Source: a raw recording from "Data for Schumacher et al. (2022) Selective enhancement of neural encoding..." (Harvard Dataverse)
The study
The authors use two-photon imaging of GCaMP6s (brighter when calcium rises) in layer 2/3 neurons of primary visual cortex in awake, head-fixed tree shrews, before and after training on a fine go/no-go orientation discrimination. This is animal t05, doing the task before learning.

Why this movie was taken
It is one of four recordings of this animal (task and passive viewing, before and after learning; task sessions 30 days apart), collected to compare responses across training. The animal licks to start a trial, sees static gratings for 0.5 s, and is rewarded for licking after 135 deg, not 90 or 112.5 deg. Left: fluorescence. Right: dF/F of the same field (F0 = each pixel's 20th percentile), black 0.05 to white 1.0. 210 frames, 0.2652 s each, 0 to 55.7 s, from 3422 s into a 3687 s recording; window picked for its many trials. Grating onsets: 135 deg at 4.0, 15.2, 28.4, 42.8 s; 112.5 deg at 13.2 s; 90 deg at 26.4, 40.8 s. Rewards: 4.9, 16.0, 29.2 s; hint drops: 4.5, 28.9 s. Motion-registered, averaged in fours, smoothed; flickering grain is photon noise, edge lines can come from registration. Pixel size not recorded.

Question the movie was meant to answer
Does fluorescence change around gratings, licking or rewards, where in the field, and does it differ between orientations?

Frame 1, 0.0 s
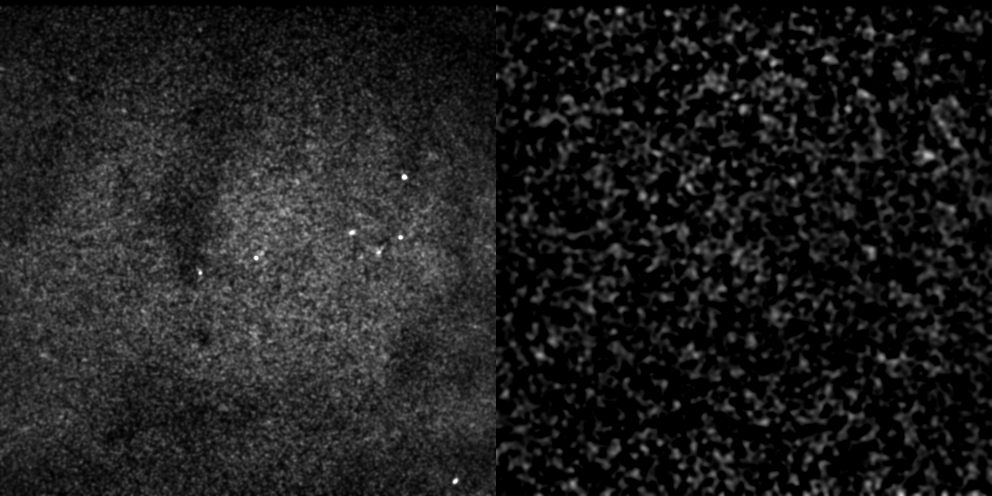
Layer 2/3 neurons of tree shrew primary visual cortex receive visual input, largely relayed through layer 4, and exchange signals with one another through dense local connections. In tree shrews these neurons are known to be grouped into orientation columns, so neighbours prefer similar edge angles and a grating should drive patches of cells rather than a random scatter. Spikes open voltage-gated calcium channels, and GCaMP6s brightens as it binds the incoming calcium. It rises over a few hundred milliseconds and fades over about a second or more, so a 0.5 s grating can leave a signal that outlasts it and overlaps with licking or reward. The experiment asks whether 135 deg, the rewarded angle, recruits different neurons from 90 and 112.5 deg before the animal has learned the distinction.

Four seconds before the first grating, the network shows no coordinated activity: dF/F is scattered grain across the field, with no cluster of cells standing out, though calcium changes below the 0.05 cutoff would be hidden. Resting fluorescence is diffuse, probably mostly from neuropil, the mesh of dendrites and axons, and darker bands probably mark overlying blood vessels. The few intense points have no matching dF/F signal, so their brightness alone does not indicate firing.

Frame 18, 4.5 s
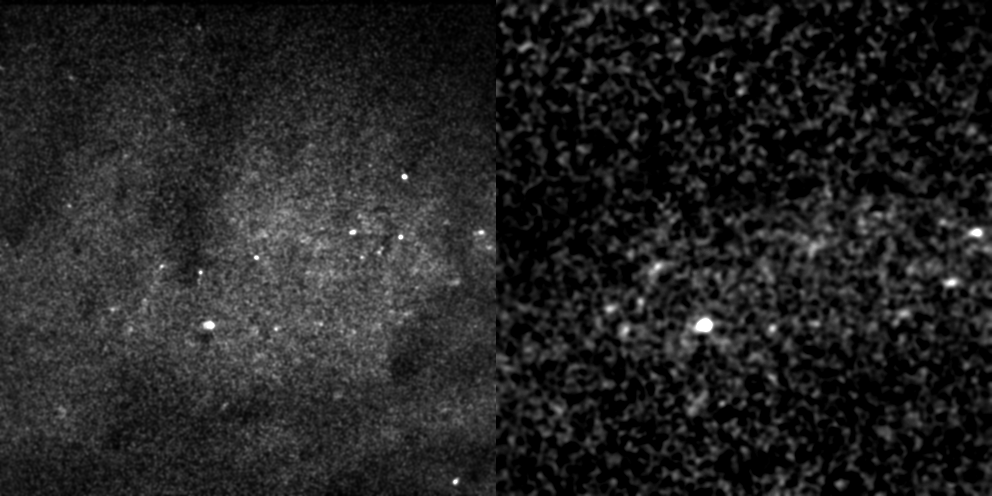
The first 135 deg grating drives a sparse set of neurons within half a second. The network was still quiet at 3.7 s, but by 4.5 s one cell body, barely visible at rest, has a saturating dF/F signal, probably from a burst of spikes. A handful of other compact spots, likely cell bodies or short stretches of process, light up more weakly on both sides of it.

Around them, dF/F rises faintly in a broad band across the middle of the field, while the tissue above stays at grain level. This is probably neuropil calcium, from active axons and dendrites, and the band could be a domain preferring angles near 135 deg or the part of the retinotopic map the grating covers. The 90 and 112.5 deg trials can help separate these.

Reward has not yet come, and the hint drop is too recent to explain much of a GCaMP6s rise, so visual drive is the likeliest cause, though licking or arousal could contribute. The persistently bright points still show no matching dF/F.

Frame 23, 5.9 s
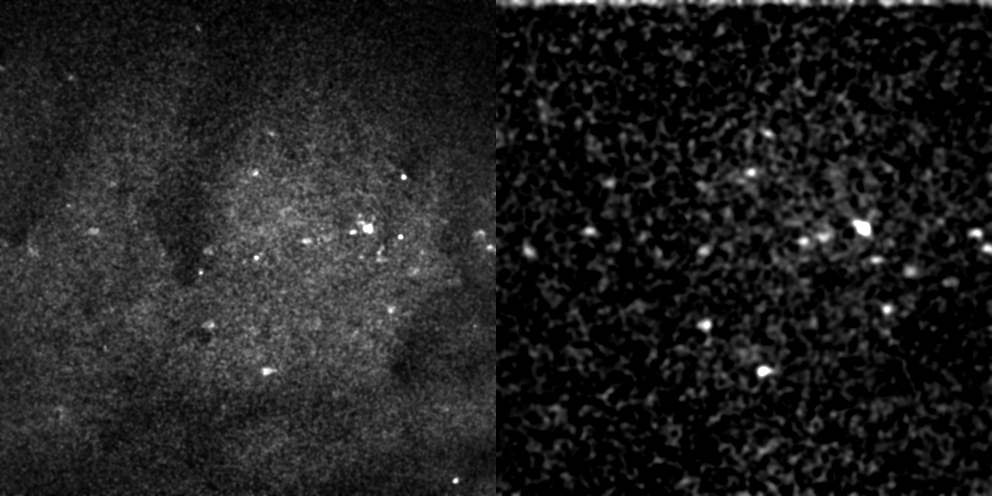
A second group of neurons becomes active as the first response decays, so the network is not simply holding its answer to the 135 deg grating. The first cell stays saturated until about 5.3 s, then shrinks and dims by 5.9 s, as expected when spiking slows and calcium is cleared. Meanwhile one cell in the old band and another below it rise faintly by 4.8 s, are clear at 5.1 s and near their peaks by 5.6 s. Several weaker spots follow, some in tissue that had been silent. The neuropil rise shifts beyond its original band, then largely fades.

These late cells start within about 0.3 to 0.6 s of the end of the grating, at or just before the 4.9 s reward, so the reward itself is unlikely to start them, although frame averaging blurs the order. Grating offset, the hint drop, licking or arousal could; one trial cannot separate these. The bright registration edge switches on between 4.5 and 5.1 s, so the brain probably moved a little, perhaps with licking. However, the fine resting texture stays in focus and the new cells brighten at different times, which favours real calcium rises.

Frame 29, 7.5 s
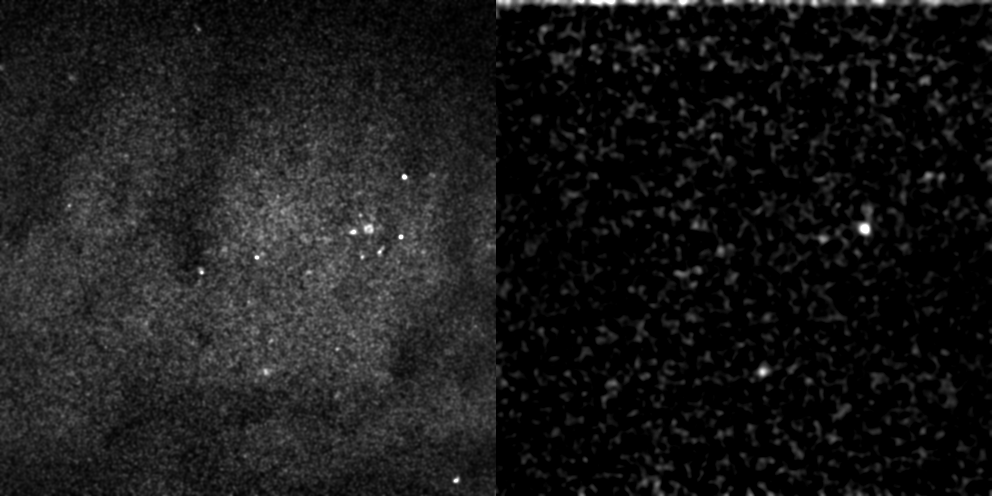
Most of the late-active group falls silent together, so the activity around reward was a brief episode rather than a lasting change of state. Many of the weaker cells fade towards grain level between 5.9 and 6.4 s, and the neuropil rise goes with them, as expected when spiking drops and calcium is cleared. The registration edge stays bright while these cells vanish, which weakens the idea that a lasting brain shift had exposed them.

Decay is uneven. The strongest late cell still has a saturated core at 7.5 s, and its raw fluorescence has lost only about a quarter of its peak rise in two seconds. The grating-driven cell lost more than half of its rise in under a second, so the late cell probably kept firing rather than simply clearing a large calcium load. The strong cell below it drops to about a third of its peak by 6.9 s, then recovers to nearly half by 7.5 s, which probably reflects a few more spikes.

One other neuron, on the flank of the field, rises at 6.7 s, peaks near 6.9 s and fades by 7.5 s. It starts well after grating and reward, so spontaneous firing or continued licking are possible causes.

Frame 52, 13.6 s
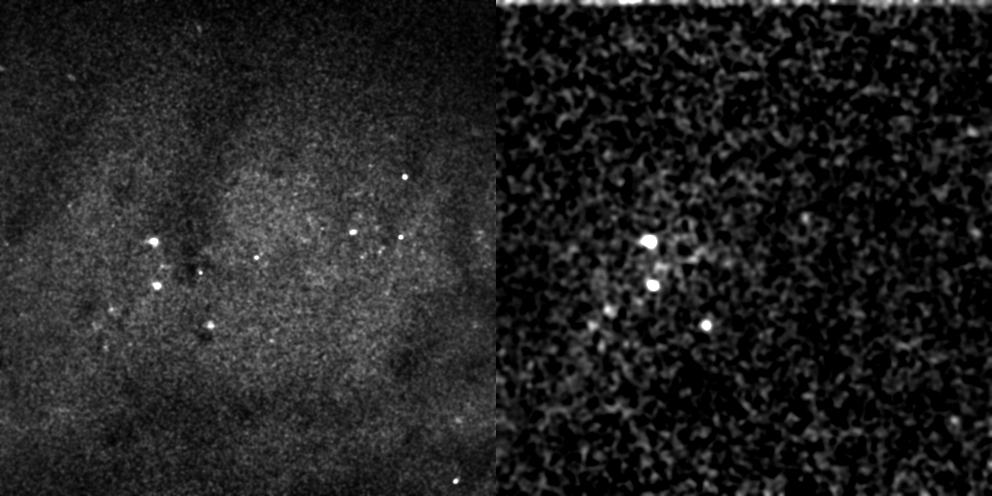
The 112.5 deg grating, on for about 0.4 s, drives a local cluster of neurons in a network that had been nearly quiet a second earlier. Three compact cell bodies, inconspicuous in raw fluorescence at 12.5 s, now saturate dF/F, and several weaker spots light up beside them. Such a steep rise probably reflects bursts of spikes. A dF/F haze around the cluster may be neuropil calcium from active local axons and dendrites.

One of the three sits exactly where the cell that led the 135 deg response was, so that neuron answers both angles, here with a rise a little over half as large. Such broad tuning is expected for angles only 22.5 deg apart. The other two strong cells did not respond to 135 deg, so the two populations overlap only in part. The shift of the haze towards the cluster fits a patch preferring angles near 112.5 deg.

No reward or hint drop precedes the rise, so visual drive is the likeliest cause; the trial-starting lick remains possible. The two cells still active at 7.5 s stay silent here. They had faded to grain level by about 9 s. Before the grating, only isolated sites were active: at the field's flank at 8.5 to 9.6 s, at two lower sites near 10.7 s and weakly at a lower site from 12.3 s, probably spontaneous firing.

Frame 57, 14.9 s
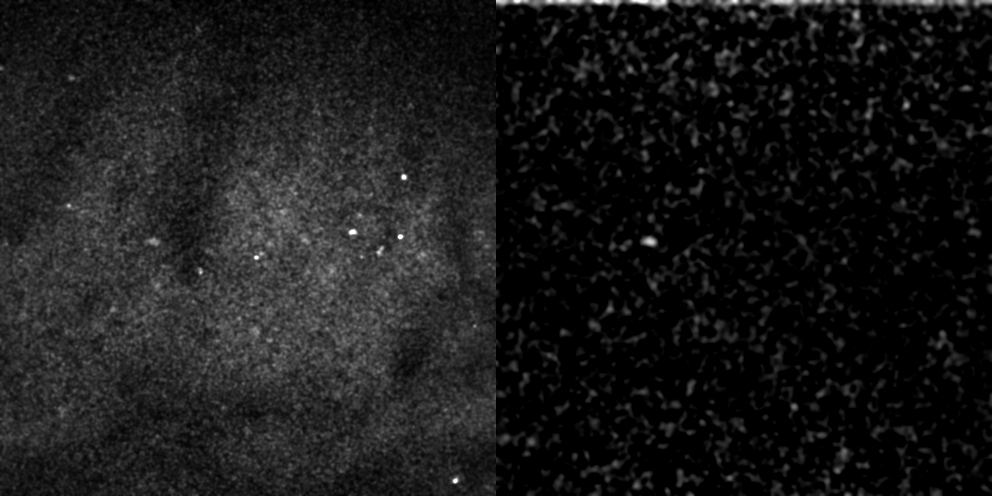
The 112.5 deg response keeps building briefly after the grating ends at about 13.7 s, then collapses within a second. One weak neuron beside the cluster reaches saturation by 13.9 s, and a smaller spot across from it appears, while one of the original three cells is already fading. These offsets suggest each cell has its own spike timing, though GCaMP6s lag blurs the order. The neuropil haze peaks near 13.9 s and fades first; the cell bodies follow, and only the strongest still glows at 14.9 s. Their staggered decline points to calcium clearance rather than a single focus shift.

Separate cells nearer the middle and on the far flank also brighten between 13.9 and 14.4 s, so the response is less local than I described earlier.

No second wave follows, unlike after the first 135 deg trial. That fits the late group being tied to reward or licking, but orientation-dependent responses remain possible. The network is almost back to baseline before the next 135 deg grating.

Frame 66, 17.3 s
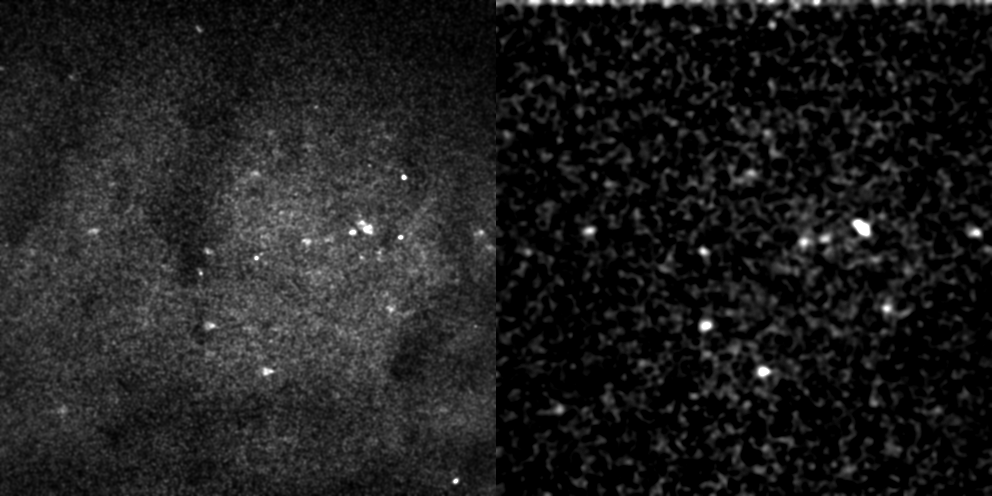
The second 135 deg trial again drives the network in two waves. One neuron saturates dF/F by 15.5 s, about 0.3 s into the grating, and a neuropil haze then spreads diagonally from its surroundings by 16.0 s, while a few weaker cells light up, two on the far flank. The early cell occupies the same place as the one that led the first trial, which makes it a repeatable visual response. It was also one of the three strong cells after 112.5 deg, but its rise is now about half as large again, so it prefers 135 deg rather than answering it alone. Its firing resumes from near baseline only two seconds after that response.

Between 16.0 and 16.5 s, a scattered second group switches on across the field, including the same strong mid-field cell and lower cell that fired late in the first trial. Meanwhile the early cell shrinks and the haze fades by 17.3 s. No hint drop came this time, so the hint is not needed. The late cells begin to rise within a frame of the 16.0 s reward, so the lick that earned it, or arousal before it, fits at least as well as the reward; delayed 135 deg responses remain possible. The registration edge does not change as they appear, so they do not need a brain shift.

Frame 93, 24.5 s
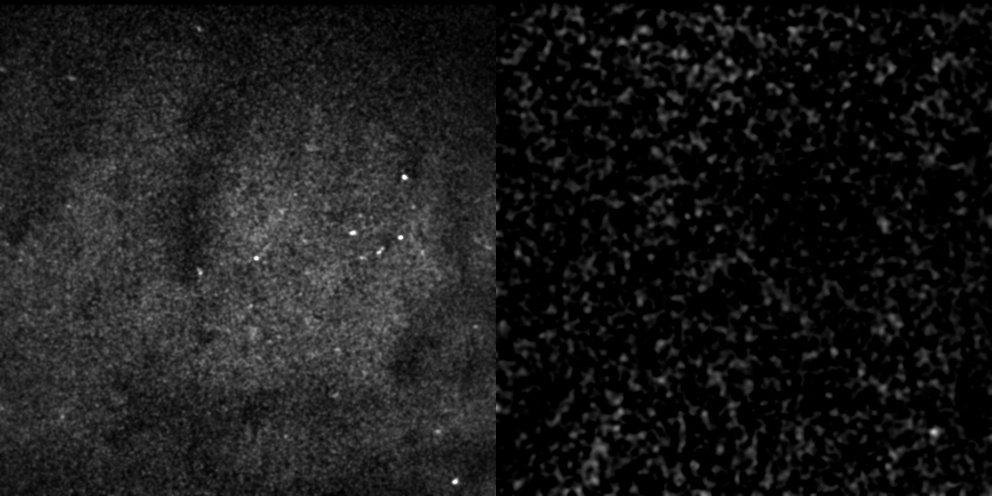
The second 135 deg trial is followed by a third round of activity, long after the grating has ended, before the network falls quiet. At about 17.8 s a neuron that had fired with the 112.5 deg cluster saturates dF/F again with no grating on, so its activity is not purely stimulus-driven; it stays bright past 18.7 s. By then the 135 deg leader is silent, while the lower late cell persists at about half its peak. A local cluster lights up around that lower cell within a neuropil haze, with another cell in mid-field and several toward the far flank. By 19.7 s most of these are fading while a few others glow weakly.

No grating or hint explains this round; continued licking, arousal or spontaneous local activity could. The registration edge disappears and several persistently bright points dim from 18.4 s, so a small depth shift probably changed which cells are in view. The 112.5 deg cell rose before that shift, and the local haze also favours real firing, so the response has more than two waves.

The strong mid-field cell outlasts its neighbours, as the strongest late cell did in trial one, and brightens again near 19 s, probably through repeated spiking. It is gone by 20.8 s, falling about as fast as the grating-driven cells did. Apart from isolated weak spots, the network then stays quiet until 24.5 s.

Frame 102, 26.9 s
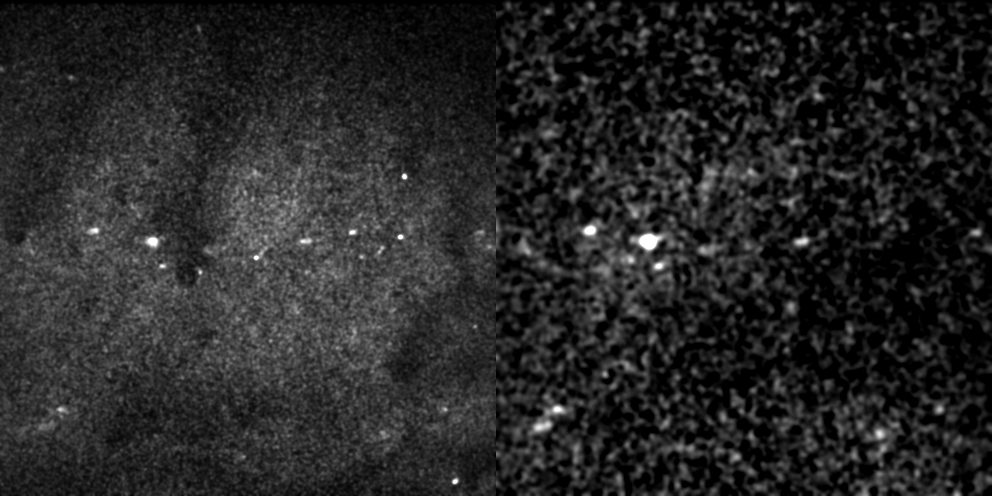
The 90 deg grating drives a sparse, spread-out set of neurons from a quiet network, so this unrewarded angle also recruits cells. At 26.1 s almost nothing stands out. By 26.7 s, about 0.3 s after onset, one cell body has saturated dF/F while a neighbour is just appearing; by 26.9 s that neighbour is strong and smaller spots light up below. The leading cell is the one that responded most strongly to 112.5 deg, with an equally large rise, and it stayed silent in both 135 deg trials, so its preference probably lies between 90 and 112.5 deg. The 135 deg leader does not respond.

A mid-field cell and a pair on the distant lower flank join in, so recruitment extends beyond one local patch. The staggered brightening probably reflects different spike timing or firing rates.

A faint dF/F rise across much of the field, strongest around the leading cells, may be neuropil calcium. The fine resting texture stays stable, which favours firing over a depth shift. Without reward or a hint drop, visual drive is likeliest, though the trial-starting lick remains possible. One weak cell on the opposite lower flank was active from 25.3 s, so the grating did not start its activity.

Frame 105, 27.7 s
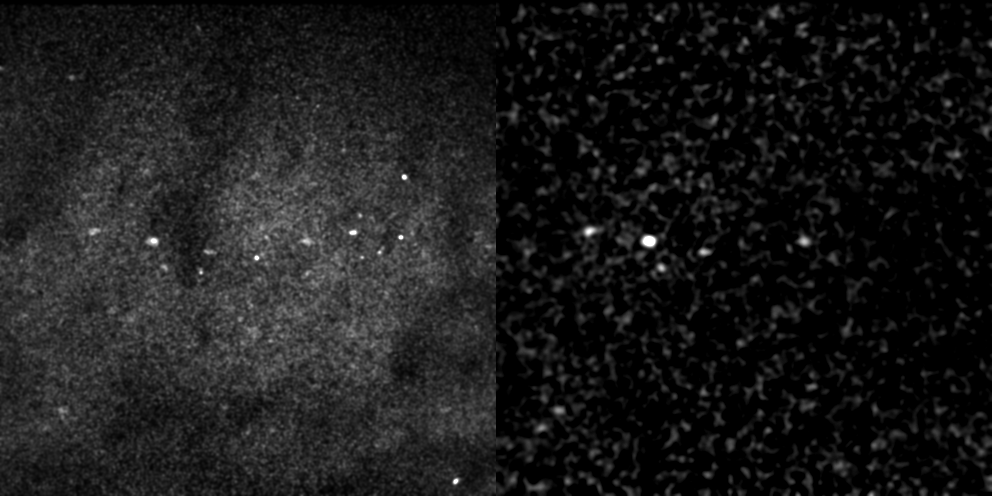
The 90 deg response peaks just after the grating ends, then declines without a second wave. By 27.2 s one more cell joins beside the leading neuron, and the mid-field cell and one of the lower-flank pair strengthen while the other is already fading. All of these weaken by 27.7 s, as expected when spiking stops and pumps and exchangers clear calcium. The leading neuron still saturates dF/F, but its raw fluorescence rise has already dropped by about a quarter to a third, so it too is recovering; it stays visible longest because it rose highest.

The faint rise between cells disappears faster than the cell bodies, as after 112.5 deg. Because the drop is field-wide, a brightness change may add to neuropil recovery.

Late cells had appeared by about this delay in both 135 deg trials. Their absence after a second unrewarded angle strengthens the link to reward or licking, but a delayed response specific to 135 deg would look the same.

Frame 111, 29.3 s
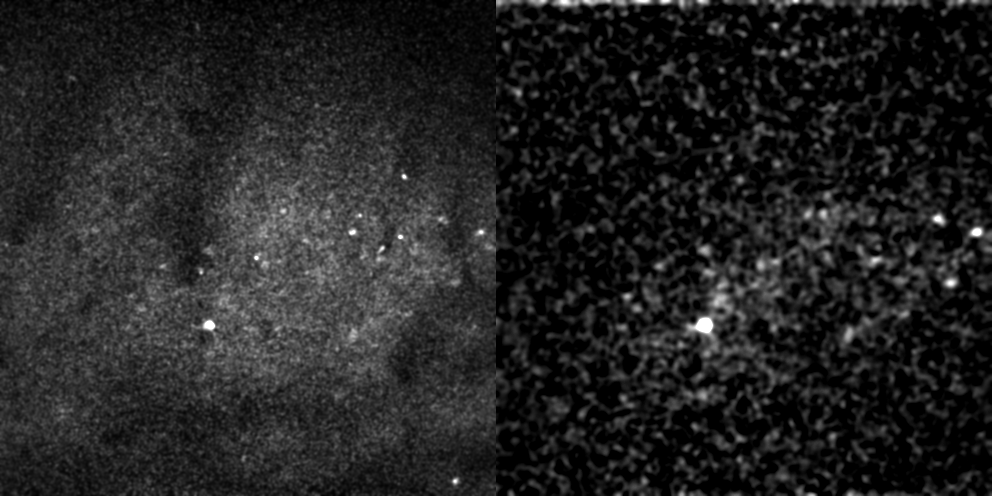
The third 135 deg grating switches the network to a different set of neurons while the 90 deg response is still clearing. The cell that led at 90 deg shrinks steadily and is only a trace by 28.8 s, so this grating did not visibly re-excite it. Another neuron appears at 28.5 s, within a frame of onset, and saturates by 28.8 s; it lies where the leader of the previous 135 deg trials was. It responded about half as strongly to 112.5 deg and not at all to 90 deg, so its tuning probably peaks near 135 deg and falls off over tens of degrees. The two leaders therefore behave as opponents across this range, and 112.5 deg is the angle that drives both.

Weaker mid-field spots and one far-flank cell also appear by 28.8 s, before the hint drop, so neither hint nor reward started this wave. Two more flank cells strengthen by 29.0 to 29.3 s, as a diagonal neuropil haze builds beyond the leading cell, much as in trial two. This later growth probably reflects sustained local axonal and dendritic activity, though hint-related licking or arousal could add to it. The reward is too recent to explain it.

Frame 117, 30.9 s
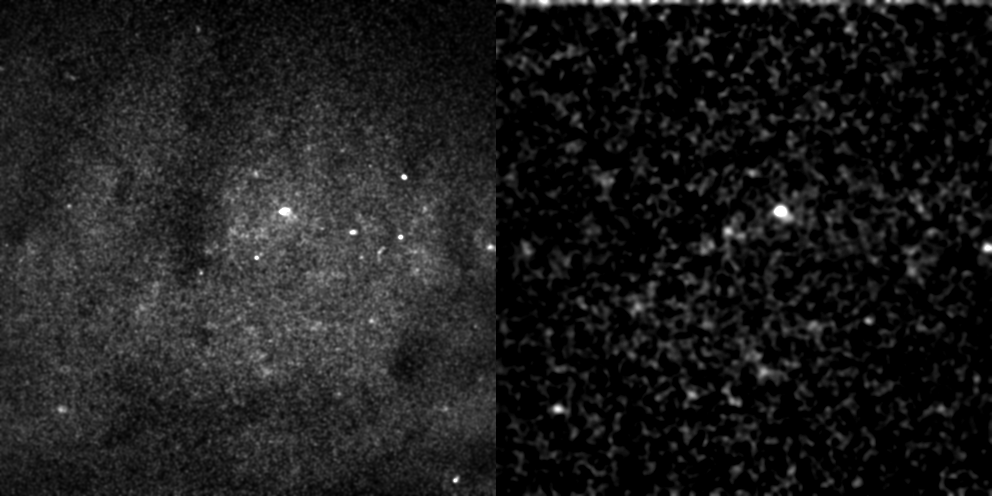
The third 135 deg trial again brings a later group of neurons on as the grating response decays. The lower late cell of the first two trials rises between 29.3 and 29.6 s, together with a mid-field site and one on the lower flank, within about 0.4 s of reward. The strongest late cell of those trials stays silent, so the late group is not a fixed set recruited together each time. The neuropil haze is broadest around 29.6 s, so local axons and dendrites are probably still active. The leading cell shrinks from 29.8 s and is a small remnant by 30.6 s, while most of the far-flank cells that responded to the grating also fade, consistent with spiking slowing and calcium being cleared.

Reward, licking and a delayed 135 deg response still occur together, so this repeat cannot separate them.

Mid-field activity is not one steady decay: two touching sites, probably neighbouring cells, glow at 29.8 s. One dominates until 30.4 s, then the other saturates at 30.9 s, probably with a fresh burst. Other cells hold their positions, so sideways motion does not explain the switch, and this late firing does not fit a simple two-wave account.

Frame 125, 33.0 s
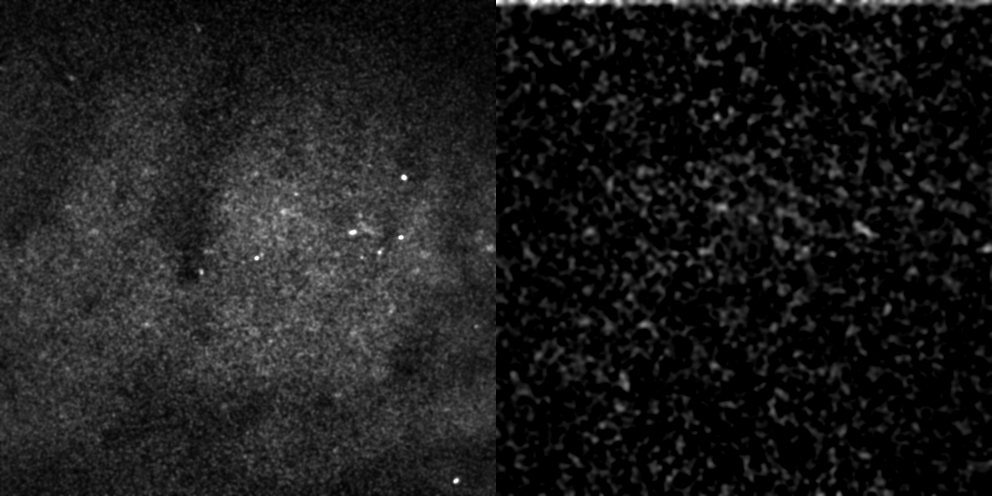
Long after the third 135 deg grating and its reward, a local group of neurons fires again, so the network is not simply settling to rest. The mid-field cell stays saturated and its signal extends on one side, perhaps as a touching neighbour joins in. By 31.7 s a cell on its flank switches on: it is the strongest late cell of the first two trials, now firing more than two seconds after reward instead of beside it. Two cells below also light up, one of them the lower late cell with a second rise, and more follow by 32.2 s within a growing neuropil haze, as expected if local axons and dendrites are active together. A clustered round also appeared about 3 s after reward in trial two, but not in trial one. The loose timing argues against a simple response to reward; continued licking, arousal or spontaneous local activity could explain it.

Nearly all of it fades between 32.2 and 33.0 s, with the flank cell last to go. It loses half its signal in about half a second, much as the grating-driven cells do, so stopped spiking and calcium clearance are enough. The fine resting texture holds steady, with little sign of a depth shift.

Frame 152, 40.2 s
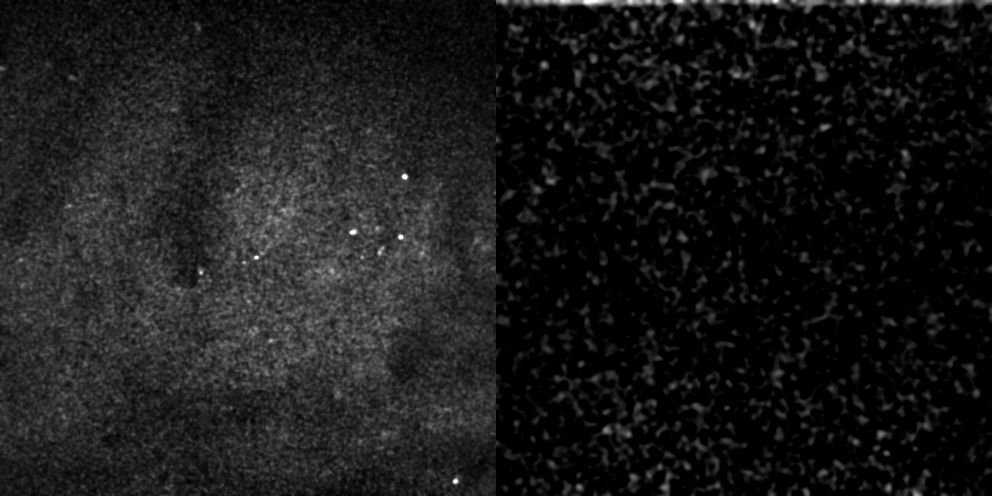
The network spends most of this gap between trials at rest, broken by one brief local round of firing. The flank cell left from the previous round is gone by 34.1 s, and the rest of that group does not reappear in the following seconds, so its recovery is complete.

At 35.4 s, three compact spots light up around the lower end of the dark vessel-like band, and at least two also stand out in raw fluorescence, so they are probably neurons firing. One is a strong member of the 112.5 deg cluster, reactivated at roughly half its grating response with no stimulus on. Most of this round is silent by 36.8 s; one site glows weakly again at 37.8 s. With no grating for about 7 s and reward 6 s past, spontaneous local activity is likely, though licking or arousal could contribute. The faint field-wide rise at 35.4 s may be neuropil calcium or a brightness change.

A lone lower cell appears at 38.9 s. By 40.2 s the network is back at grain level, a clean baseline for the coming 90 deg grating.

